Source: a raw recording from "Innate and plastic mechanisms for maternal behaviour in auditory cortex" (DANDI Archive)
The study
Isolated mouse pups emit ultrasonic distress calls. The authors imaged calcium in excitatory or inhibitory neurons of the auditory cortex of female mice while playing pure tones, pup calls and calls morphed to be faster or slower, to ask how much sensitivity to pup calls is innate and how experience with pups and oxytocin shape it.

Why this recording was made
It is one of many. Mouse NV108 (C57BL/6) is a pup-naive virgin female never co-housed with pups, a control for hearing calls under the microscope on three consecutive days; this is day 2. Two prototypical calls (j5b, j6b; most common interval between syllables) and one non-prototypical call (j1a) were played; sound times are not stored. Two-photon imaging in vivo, one grey panel: a calcium indicator (type not recorded) in excitatory neurons brightens as calcium rises with firing. Frames are 0.256 s apart, 0 to 58.11 s, an excerpt from raw frames 900-1133 of 1220. A 7-frame running mean (1.8 s) and spatial smoothing blur brief events; fine flicker is photon noise. Contrast is fixed; motion and bleaching are uncorrected. Scale is unknown; the picture may be rotated or mirrored.

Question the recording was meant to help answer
Do excitatory neurons in a pup-naive female change brightness while pup calls are played, and if so which cells, when and how strongly?

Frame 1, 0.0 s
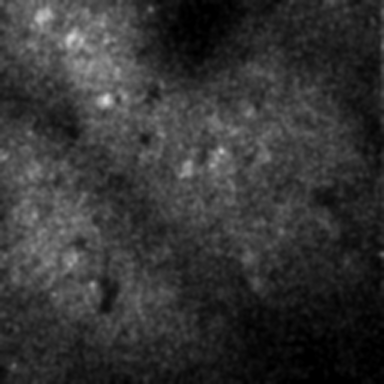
The excitatory neurons of this auditory cortex sit in a dense felt of their own dendrites and axons, the neuropil, and carry a calcium indicator. When such a cell fires, voltage-gated channels admit calcium; the indicator brightens quickly, then dims over roughly a second or more as pumps clear the calcium. Sound normally reaches these cells through the thalamus and local cortical connections, while unlabelled inhibitory neurons limit how many fire and for how long. The experiment asks whether pup calls recruit these neurons in a female with no pup experience, and whether call timing matters.

At the start, the population looks mostly quiet or only weakly active. A handful of cell bodies stand out from the diffuse neuropil glow, including one compact bright soma at the top of the close-up and a small cluster near the field's centre, while most cells barely separate from the background. One frame cannot tell whether these cells are firing or simply hold more indicator or resting calcium; only a rise and decay would show that. The small sharp dark gaps are probably vessels or unlabelled cells, and the broad dim zones probably lie under surface vessels or express poorly, so darkness there does not mean silence.

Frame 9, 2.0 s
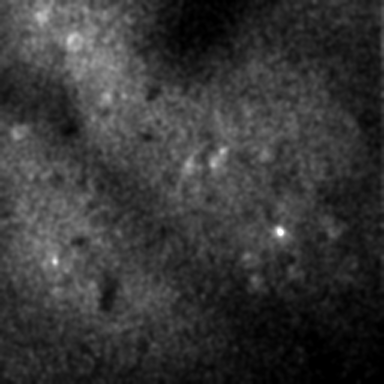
A small structure at lower right is probably filling with calcium, while the compact upper-left neuron loses signal, but a brief, small tissue movement overlaps both. The lower-right structure brightens from about 0.5 s to well over twice its surroundings by 2.0 s. It is only about two thirds as wide as a soma here, so it is probably a dendrite segment or the edge of a cell. The compact neuron dims mainly between 1.0 and 2.0 s, as if pumps were clearing calcium left by firing before the excerpt began.

From about 1.3 s the fine pattern of the neuropil matches its usual form less well, and the field slides sideways by less than a tenth of a soma width. Part of the mismatch remains after allowing for that slide, so depth may have changed slightly too. Breathing or a small body movement could do this. It cannot easily create a rise this large at one spot while the central pair stays visible, so local calcium entry remains the better reading.

The neuropil also brightens by about 2 to 4%. That could be diffuse activity, but the movement makes it uncertain.

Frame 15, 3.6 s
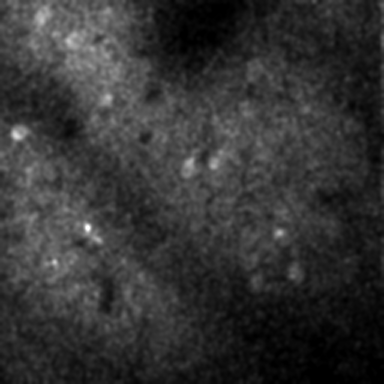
Several separate structures probably take in calcium one after another, and the clearest is a neuron at the left edge of the field. Its soma rises from the level of the neuropil at 1.5 s to about two and a half times its surroundings at 3.1 s, then begins to fade. A rise that large in one cell body, with neighbours a few soma widths away unchanged, fits a burst of action potentials opening voltage-gated calcium channels.

The small lower-right structure loses half its extra signal by about 3.3 s, a decay that fits calcium clearance. A fainter soma just below it brightens to about 3.3 s. At lower left, a small spot with a short tail appears from about 2.6 s and is near its peak at 3.6 s. It is only half a soma wide, so it is probably a dendrite segment.

The small tissue movement is settling by 3.1 to 3.6 s, as the neuropil pattern returns toward its usual form, while the active structures keep their places. The neuropil reaches about 5% above its usual level near 2.5 s and falls back, which may partly reflect that movement. Nothing shows that the whole population fired.

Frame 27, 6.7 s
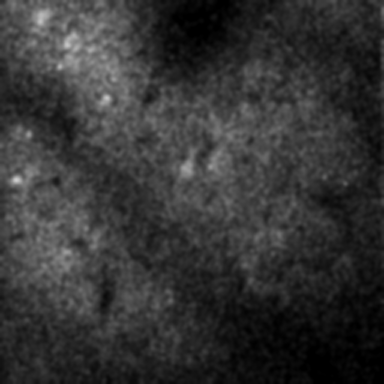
The neurons and processes that brightened are now clearing calcium. The left-edge soma falls to half of its extra signal by about 4.9 s and keeps fading slowly, as expected when pumps and exchangers extrude calcium after firing stops. This supports the earlier reading that the cell fired. The lower-left spot peaks near 3.8 s, is at half strength by 5.1 s and merges with the neuropil by about 6 s. The lower-right soma follows a similar course. Decays lasting one to two seconds fit an indicator transient stretched by the running mean.

The neuropil pattern is still slightly off its usual form around 5.1 to 5.6 s, with a sideways offset of less than a tenth of a soma width. That is too little to remove whole somata from view, and the unlabelled gaps change no more than photon noise would make them.

The central pair and the uppermost somata persist with little change, so they show no new firing. A compact spot at the left edge, smaller than a soma, brightens between 6.1 and 6.7 s. It is a new candidate for calcium entry into a dendrite or a cell's edge.

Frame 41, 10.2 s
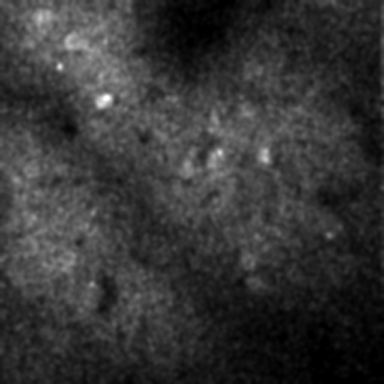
A few scattered excitatory neurons fire in the last second of this interval, while the sampled tissue stays in place. The compact upper-left soma changes slowly until about 9.5 s and then brightens steeply to 10.2 s, so calcium is entering faster than pumps remove it. A soma to the right of the central pair behaves similarly. It is indistinguishable from neuropil at about 8.4 s and roughly twice as bright as its surroundings by 10.2 s. A small spot beside the upper-left somata also brightens, for the second time after a weaker rise near 7.2 s, so it is probably a process carrying repeated calcium entry.

The left-edge spot peaks near 7.7 s, is at half strength by 8.7 s and then fades slowly, a plausible calcium transient.

The neuropil pattern and the positions of the unlabelled gaps now match those of the rest of the field, so movement does not explain these rises. The neuropil rises by only about 2 to 3%, so the strong activity is confined to a few cells. Without sound times, none of it can be tied to a call.

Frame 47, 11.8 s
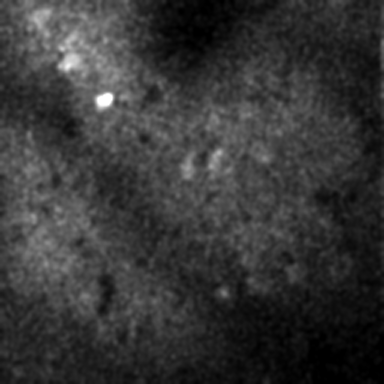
The compact upper-left neuron keeps firing, and a second, broader neuron just above it now joins. The compact soma brightens until the display limit hides its true peak, and it is still near that limit at 11.8 s. A burst or repeated spikes, with calcium entering faster than pumps remove it, would give this, although the running mean also stretches brief events.

The broad upper-left soma rises from neuropil level at about 10.5 s to clear prominence by 11.8 s. The small spot at its edge, which peaked near 10.5 s, fades as the soma brightens. The spot may be one of that cell's processes or belong to another cell. A faint lower-right structure also appears from about 10.8 s and brightens to 11.8 s.

The soma right of the central pair peaks near 10.2 s and drops to half by about 11.5 s, as calcium clearance after a brief bout would produce.

The fine pattern of the neuropil and the unlabelled gaps hold steady, so these are changes in individual cells. The neuropil rises by only a few per cent, and activity remains sparse.

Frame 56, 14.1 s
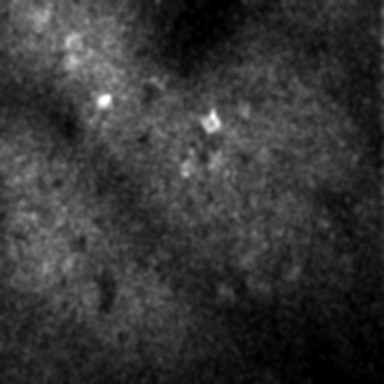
An excitatory neuron just above the central pair has fired. Its cell body emerges from faint neuropil at about 12.5 to 12.8 s, brightens steeply and is near its peak at 14.1 s, more than twice as bright as its surroundings. It shows a ring around a darker centre, with tapering corners and a longer upward process. That fits indicator-filled cytoplasm around a nucleus, with calcium or indicator also in the bases of its dendrites, and the shape suggests a pyramidal cell. The running mean may have stretched a sudden onset into the ramp.

The broad upper-left neuron peaks near 12.3 to 12.5 s and falls by half within about two seconds, completing a calcium transient. The compact neuron below it also peaks near 12.3 s and then declines, so these two neighbours may share some input. At lower right, a faint triangular soma brightens to about 13.1 s and fades.

The neuropil pattern does not change, so these cells are firing and clearing calcium within a stable view. Their peaks are spread over about two seconds, with only a 2 to 5% rise in the neuropil, so activity is sparse and cannot be tied to a call.

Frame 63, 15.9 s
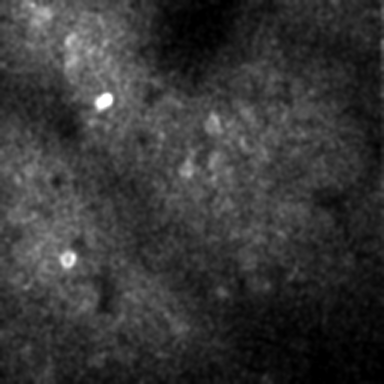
Another excitatory neuron, at lower left, has fired. Its cell body is barely visible at 14.1 s and climbs to more than twice its surroundings by 15.9 s, as a bright ring of cytoplasm around a nucleus that excludes indicator. The unlabelled gap beside it varies no more than noise would allow and the neuropil pattern stays fixed, so calcium entry explains the rise.

The compact upper-left neuron dims until about 14.8 to 15.1 s, then jumps back within half a second and saturates over a larger area. This suggests a second bout of firing before the first had cleared. The neuron above the central pair peaks near 14.3 s and falls by half by 15.9 s while the pair persists. That fits calcium clearance and supports the firing reading.

Two faint somata, one at lower right and one near the bottom of the field, also brighten briefly to about 15.4 s. Neuropil toward the bottom rises by about 6% near 15.9 s, against 1 to 4% elsewhere. A local rise could mean shared input to that part of the network. Even so, the cells peak at different times, so activity looks staggered; without sound times, a call cannot be credited.

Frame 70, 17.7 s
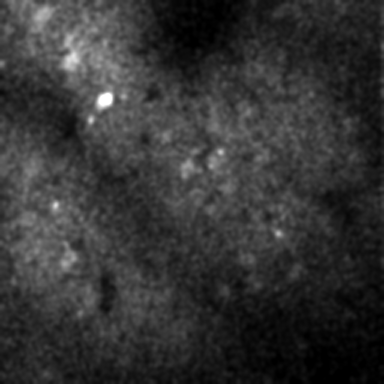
The lower-left neuron clears calcium while the broad upper-left neuron fires a second time. The lower-left soma drops to half of its extra signal by about 17.2 s and its ring becomes patchy as it nears the noise. The neuropil around it keeps its pattern, so this is the decay that completes a calcium transient and supports the firing reading.

The broad upper-left soma rises again from about 16.1 s to a peak near 17.4 s, as strongly as in its first bout five seconds earlier. The compact neuron just below stays saturated and still grows slightly, so its calcium remains high, though clipping hides detail. A short streak appears beside the compact neuron by 16.9 s and condenses into a spot, perhaps one of its dendrites.

Small spots at left and lower right brighten at about the same time and are near their peaks at 17.7 s. They are narrower than somata, so they are probably dendrites or axons taking in calcium. With so many separate events in the field, a few should coincide by chance, so their timing alone does not show shared input. The neuropil falls slightly overall, so there is no population-wide rise.

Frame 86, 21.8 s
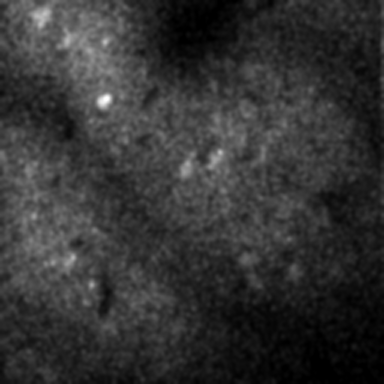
The compact upper-left neuron begins to clear calcium while two other neurons fire. Its saturated core holds through about 18.9 s and shrinks by 21.8 s, but the dimming slows to a near plateau from about 21.5 s. Pumps are probably outpacing calcium entry as firing tapers. Clipping hides exactly when the decline began. The spot beside it fades by about 19.7 s, as do the other small spots, consistent with calcium clearing from those processes. The broad upper-left neuron is back at neuropil level by about 21 s.

The lower-left neuron fires again. Its soma rises from about 19.2 s, peaks near 20.7 s at about two thirds of its first height and falls by half by 21.5 s. At lower right, a triangular, pyramidal-looking soma peaks at the same moment and fades on a similar course. Two distant cells rising together could share input, but one coincidence is weak evidence.

The neuropil's fine pattern stays the same through both rises, so neither needs refocusing to explain it. The neuropil rises by about 3% near 20 s, far less than the active somata, so recruitment remains sparse.

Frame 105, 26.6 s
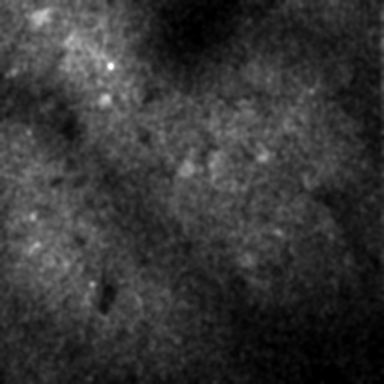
The compact upper-left neuron finishes a long calcium elevation in steps. Its signal nearly levels off between about 21.5 and 23.0 s, falls again to 25.3 s, and then stays low through 26.6 s. Counting from about 18.9 s, the decline lasts roughly six seconds. In other cortical recordings with genetically encoded indicators, signals fall by half in about 0.1 to 2 s once firing stops [PMC4177405]. A stepped, six-second decline therefore suggests that firing tapered off rather than stopped, although strong calcium buffering by the indicator could add to it.

A small, sharp spot above it is faint at 25.9 s and intensely bright by 26.6 s. It is about half to two thirds as wide as a soma, so it is probably a dendrite segment filling with calcium. The soma right of the central pair, faint at about 24 s, rises again from 25.6 s and is probably beginning another transient.

The unlabelled gaps and the neuropil pattern hold steady, so these changes belong to individual cells. The neuropil changes by only 1 to 2%, with no sign of a population response.

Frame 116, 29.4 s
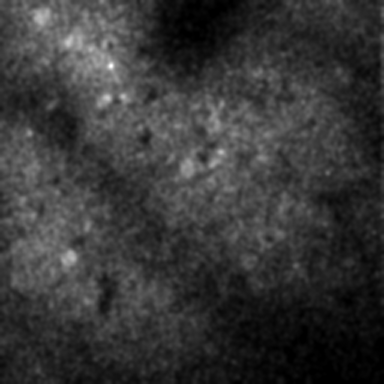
The lower-left neuron fires a third time. Its cytoplasm is barely visible at 26.9 s, stands out by 27.4 s and brightens until about 28.9 s around an indicator-poor nucleus, reaching about two thirds of its first height. It has begun to fade by 29.4 s. The unlabelled gap beside it and the surrounding neuropil pattern stay in place, so calcium entry explains the rise.

The sharp upper spot stays near saturation from 26.9 to 28.9 s and then fades in place by 29.4 s, as a dendrite clearing calcium would. A faint thin line joins the upper-left somata to the spot at about 28.2 s, so the spot is probably part of a process there. The soma right of the central pair peaks near 27.1 s and fades within about a second, completing its transient. A tiny spot at the left edge does the same near 27.9 s.

In the last half second the neuropil in the centre and right of the field begins to brighten, by about 7 to 10% at 29.4 s, while neuropil at lower left changes by about 1%. This is the start of something broader than single cells, probably many dendrites and axons becoming active together.

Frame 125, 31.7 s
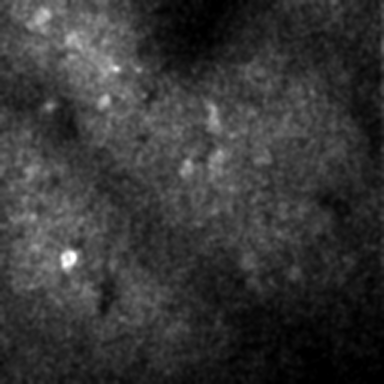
The neuropil across the centre and right of the field brightens together, a real though regional wave of activity. It climbs to about 10% above its usual level in the centre and about 13% toward the upper right at 30.2 s, then falls back to 1 to 3% by 31.7 s. The upper-left neuropil rises by about 8%, but the lower left by only 2 to 4%. The tissue does not move at this time, and a change in illumination would lift all labelled tissue alike. Many dendrites and axons therefore probably took in calcium together, within about two seconds. In visual cortex, such neuropil signals are shared over at least 200 µm and are more reliable than those of single cells [PMC5519560]. Sound-driven or spontaneous input could cause it here.

Some cells join in. The upward process of the neuron above the central pair brightens from 29.7 s to about 31.0 s, the triangular lower-right soma peaks near 30.7 s, and a small structure at the left peaks near 31.0 s.

The lower-left neuron follows. It is at its dimmest near 30.5 s, then brightens steeply until its cytoplasm saturates at 31.7 s, far above its earlier bouts, so it is probably firing a stronger burst.

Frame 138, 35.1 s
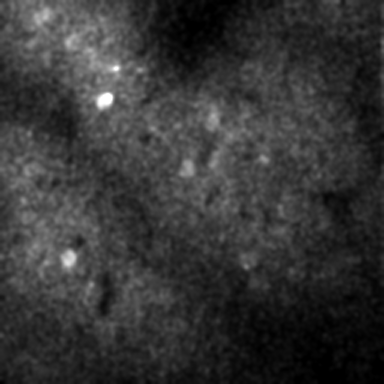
The lower-left excitatory neuron completes its strongest calcium transient, and the compact upper-left neuron then starts another. The lower-left soma stays saturated from about 32.3 to 33.5 s, so its true peak is clipped, then dims steadily to about half of its extra signal by 35.1 to 35.6 s. The unlabelled gap beside it stays dark and in place, so this is calcium clearance after a burst.

The compact neuron stays dim until about 33.8 s, then brightens steeply from about 34.3 s and saturates by 35.1 s. Its surroundings do not change, so renewed firing is very probable.

Two small, sharp spots above the compact neuron brighten together and are strongest between about 33.0 and 34.0 s. The nearer one lies close to, but apart from, the sharp spot active a few seconds earlier. They are probably segments of processes, possibly of one cell, taking in calcium together. The upward process of the neuron above the central pair stays moderately bright until about 35 s.

The wave in the neuropil is over, with changes of no more than 2 to 4%. The two strong neurons rise about three seconds apart, which favours individual activity; whether a call triggered either is unknown.

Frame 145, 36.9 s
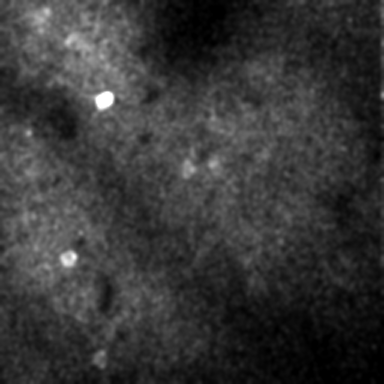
Both strongly active excitatory neurons are taking in calcium, and the lower-left one fires again before its last burst has cleared. Its signal dips at about 35.6 s and climbs back through 36.9 s to roughly two thirds of its clipped peak, showing as a ring of cytoplasm around the nucleus. The compact upper-left neuron stays saturated, its saturated area growing to about 36.4 s, so clipping hides the true peak. Thin processes reach left and down-left from its soma. They are probably proximal dendrites filling with calcium as the cell fires.

A small soma near the bottom of the field, absent at 35.1 s, reaches about twice its surroundings by 36.9 s, so it has probably fired too. The sharp spots above the compact neuron fade by 36 s, and the process above the central pair weakens, as calcium clearance would produce.

Neuropil in the left half of the field brightens by about 5 to 7% from 35.8 to 36.9 s, against 2 to 4% in the centre and right. The tissue does not shift, so this is probably a second, weaker wave of activity in dendrites and axons. It coincides with three neurons firing, which would fit shared input.

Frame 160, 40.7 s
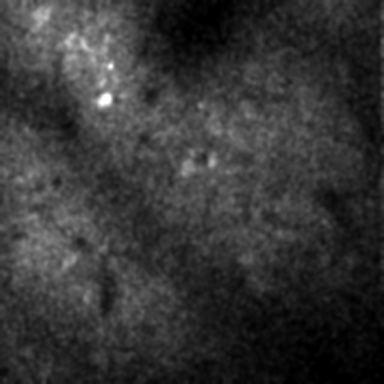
The two strongly active neurons now clear calcium while the broad upper-left neuron fires a third time. The lower-left soma peaks near 37.1 s, falls to about half by 39 to 40 s and is faint by 40.7 s, a decay of a few seconds in a steady view. The compact neuron holds its saturated area until about 38.4 s and then declines, so its firing has probably eased, though clipping hides when this began. The bottom soma fades over about three seconds.

The broad upper-left soma is at neuropil level at 36.9 s, peaks near 38.7 s as strongly as in its earlier bouts, and is down to about a third by 40.7 s. This recurrence at one fixed site supports repeated firing.

The sharp spot above the compact neuron returns at the same place it occupied around 28 s, peaks near 39.2 s and fades by 40.7 s. A thin line again runs toward it from the upper-left somata at 39.4 to 39.9 s. It is therefore probably part of one dendrite or axon that takes in calcium repeatedly. Two small spots right of the central pair flicker briefly near 39.4 s.

The second neuropil wave has ended, and most neuropil is back near its usual level.

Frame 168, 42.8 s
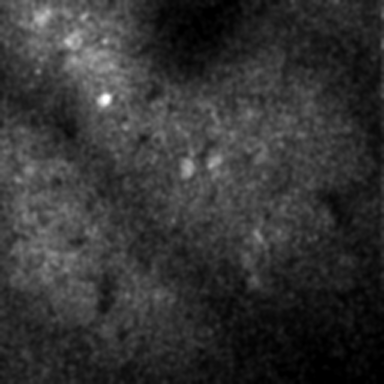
The compact upper-left neuron stops clearing calcium well above its resting level, probably because it is still firing at a low rate. It dims quickly to about 41.0 s, stays level to 42.0 s and turns slightly upward by 42.8 s. Ongoing spikes that let in as much calcium as pumps remove would give such a plateau.

Both cells of the central pair brighten modestly, the left-hand one by about a fifth near 42.2 s and the right-hand one still rising at 42.8 s. These cells have been steady until now, so this may be weak firing, but the change is only slightly larger than noise. An elongated structure at lower right also emerges by 42.5 s.

The left-edge spot brightens from about 40.7 s, peaks near 42.0 s and fades by 42.8 s. It is at the same site as the transient near 7.7 s but about half as strong, so the same process or cell edge has probably taken in calcium again. The sharp spot above the compact neuron completes its decay, and the lower-left neuron returns to its resting level.

The neuropil pattern is unchanged, so nothing here requires a shift of the tissue. Neuropil brightness stays within a few per cent of normal, and no shared response stands out.

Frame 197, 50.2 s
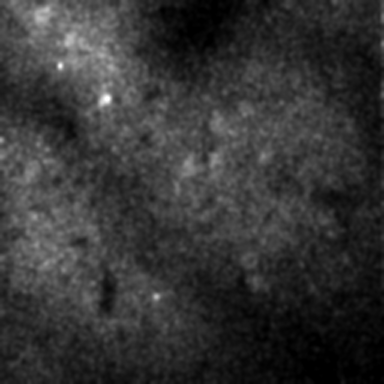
The compact upper-left neuron fires at least two further bouts, and the broad neuron above it fires a fourth. The compact soma climbs from a low near 42.0 s to peaks near 45.8 and 48.6 s, with a clear dip near 47.1 s, and declines by 50.2 s. Each rise recovers about half of what the cell had lost, so spikes are adding calcium faster than pumps remove it. The broad soma is at neuropil level at 44.0 s, peaks at 45.8 s with the compact neuron and is nearly gone by 49.2 s. The two neighbours peaked together once before, near 12.3 s, so they may share input, though two coincidences are not proof.

From about 47.6 s several small spots emerge. One at far right peaks near 48.1 s, and others near the left edge, at lower middle and beside the upper-left somata peak near 49 to 49.4 s. The upper-left spot is at the site that brightened near 10.5 s. They are about half a soma wide, so they are probably dendrites or axons taking in calcium. The fixed neuropil pattern argues against a new plane having revealed them.

The central pair returns to its usual brightness by 44.5 s. The lower-left neuron stays dim, and there is no clear common neuropil rise.

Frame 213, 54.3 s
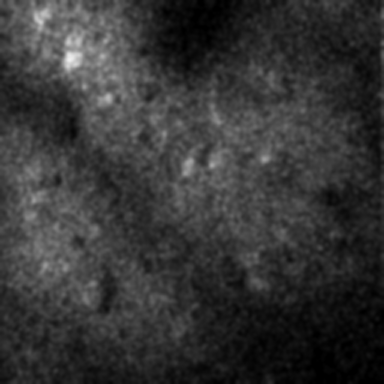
The compact upper-left neuron clears calcium as its firing ends, while the broad neuron just above it fires again. The compact soma loses its saturated core by about 51.5 s and declines steadily to near its resting level by 54.3 s. The gap to its right and the neuropil around it keep their pattern, so this is clearance.

The broad soma is faint until about 52.2 s, stands out by 53.0 s and is still climbing at 54.3 s. It lies exactly where the earlier bouts occurred, so renewed calcium entry in the same cell is very probable. The slow climb of about two seconds suggests several spikes spread over time, although the running mean lengthens any onset.

The soma right of the central pair brightens a little to about 53.5 s, and the triangular lower-right soma does so near 54.0 s. Both changes are smaller than their earlier transients.

The scattered small spots fade by about 52.2 s while the tissue stays still, which fits calcium clearing from those processes. The neuropil lies slightly below its usual level near 52.5 s and rises by at most 2 to 4% by 54.3 s, so there is no evidence of broad recruitment.

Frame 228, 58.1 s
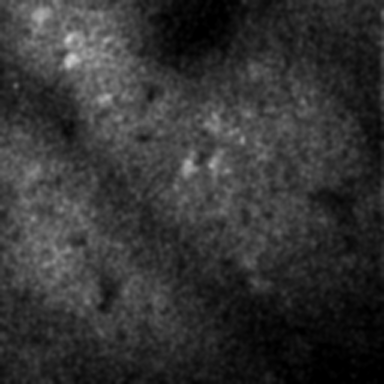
The broad upper-left neuron reaches the peak of its fifth bout of firing and begins to clear calcium. Its soma keeps brightening to about 54.8 s, stays high to 55.8 s, with the brightest part toward one side, and then falls to about 60% of that height by 57.9 s. The neuropil pattern and the gaps do not change. A decline that starts within a stable view meets the test set earlier and supports real firing. The neuron just above it keeps about the same brightness and only looks clearer as its neighbour dims.

The compact neuron below stays dim, so it shows no renewed burst. The upward process of the neuron above the central pair brightens between about 54.8 and 56.3 s and then fades, as its soma becomes faintly visible by 58.1 s. That probably reflects a small calcium transient in this cell or its dendrite. The soma right of the pair returns to its usual level.

No common neuropil rise appears. The excerpt ends as most of it ran, with individual neurons active at different times; without sound times, neither responsiveness nor unresponsiveness to calls can be concluded.

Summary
Excitatory neurons admit calcium when they fire, and pumps then clear it, so the indicator brightens and dims. The sampled tissue held steady: apart from a brief, small movement at about 1.3-3.1 s and minor settling until about 6 s, the neuropil kept one pattern. Most brightness changes in single structures are therefore real calcium transients, not drift in depth.

The compact upper-left neuron was the most active. It rose steeply from about 9.5 s, dipped at 14.8 s, rose again and declined in steps from 18.9 to 25.3 s. It rose again from 34.3 s, held until about 38.4 s, and peaked twice more at 45.8 and 48.6 s. The lower-left neuron fired five times, peaking near 15.9, 20.7, 28.9, 33.5 (the strongest, clipped) and 37.1 s. A broad neuron just above the compact one also fired five times, near 12.3, 17.4, 38.7, 45.8 and 55 s. Others fired once or a few times: a left-edge soma (3.1 s), one right of the central pair (10.2, 27.1 s), one above the pair (14.3 s), a triangular lower-right soma (3.3, 13.1, 20.7, 30.7 s) and one near the bottom (37.1 s).

Two waves crossed the neuropil. At about 29.2-31.0 s it rose by about 10% in the centre and 13% toward the upper right, but only 2-4% at lower left. At 35.8-36.9 s it rose by 5-7% in the left half.

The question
The movie answers this only partly. Excitatory neurons in this pup-naive female do change brightness. About eight somata show transients, many reaching about twice their surroundings, and the compact and lower-left neurons pass the display limit, so their peaks are lower bounds. Single-cell and single-process events are staggered and cluster in time no more than chance. The neuropil waves show that many processes can also be active together, most clearly near 30 s. Nothing ties either kind of activity to calls, because sound times are missing, and prototypical and non-prototypical calls cannot be compared. In another recording of this field on the same day, with prototypical calls only, the compact, lower-left, broad and lower-right neurons are active again, so these cells may simply be active often. Sparse responses are typical of primary auditory cortex [PMC5830453].

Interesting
1. The wave at 30 s is regional and lasts about two seconds. It could be a response to a sound, a spontaneous cortical event or a change in arousal. Confidence is high that the neuropil brightened and low for the cause. In visual cortex, neuropil is more reliable than nearby cells and shared over at least 200 µm [PMC5519560], so aligning neuropil as well as somata to sound times, and comparing with silence, would be a sensitive test.

2. The compact neuron stays bright for many seconds, longer than the half-decays of about 0.1-2 s reported elsewhere for such indicators [PMC4177405]. Its stepped declines and renewed rises favour repeated firing, but slow clearance is possible. It shows no clear ring even when dim, so indicator filling its nucleus, which can follow long viral expression and marks cell stress [PMC4177405], cannot be excluded. Confidence is high for prolonged elevation, low for its cause. Targeted electrical recording and nuclear-marker imaging would test this.

3. The compact and broad upper-left neighbours peak together near 12.3 and 45.8 s, but the broad cell also fires alone near 55 s. They might share input or be connected. Confidence is low with so few events. Correlating unclipped traces over the whole session, with neuropil subtracted, would test this.

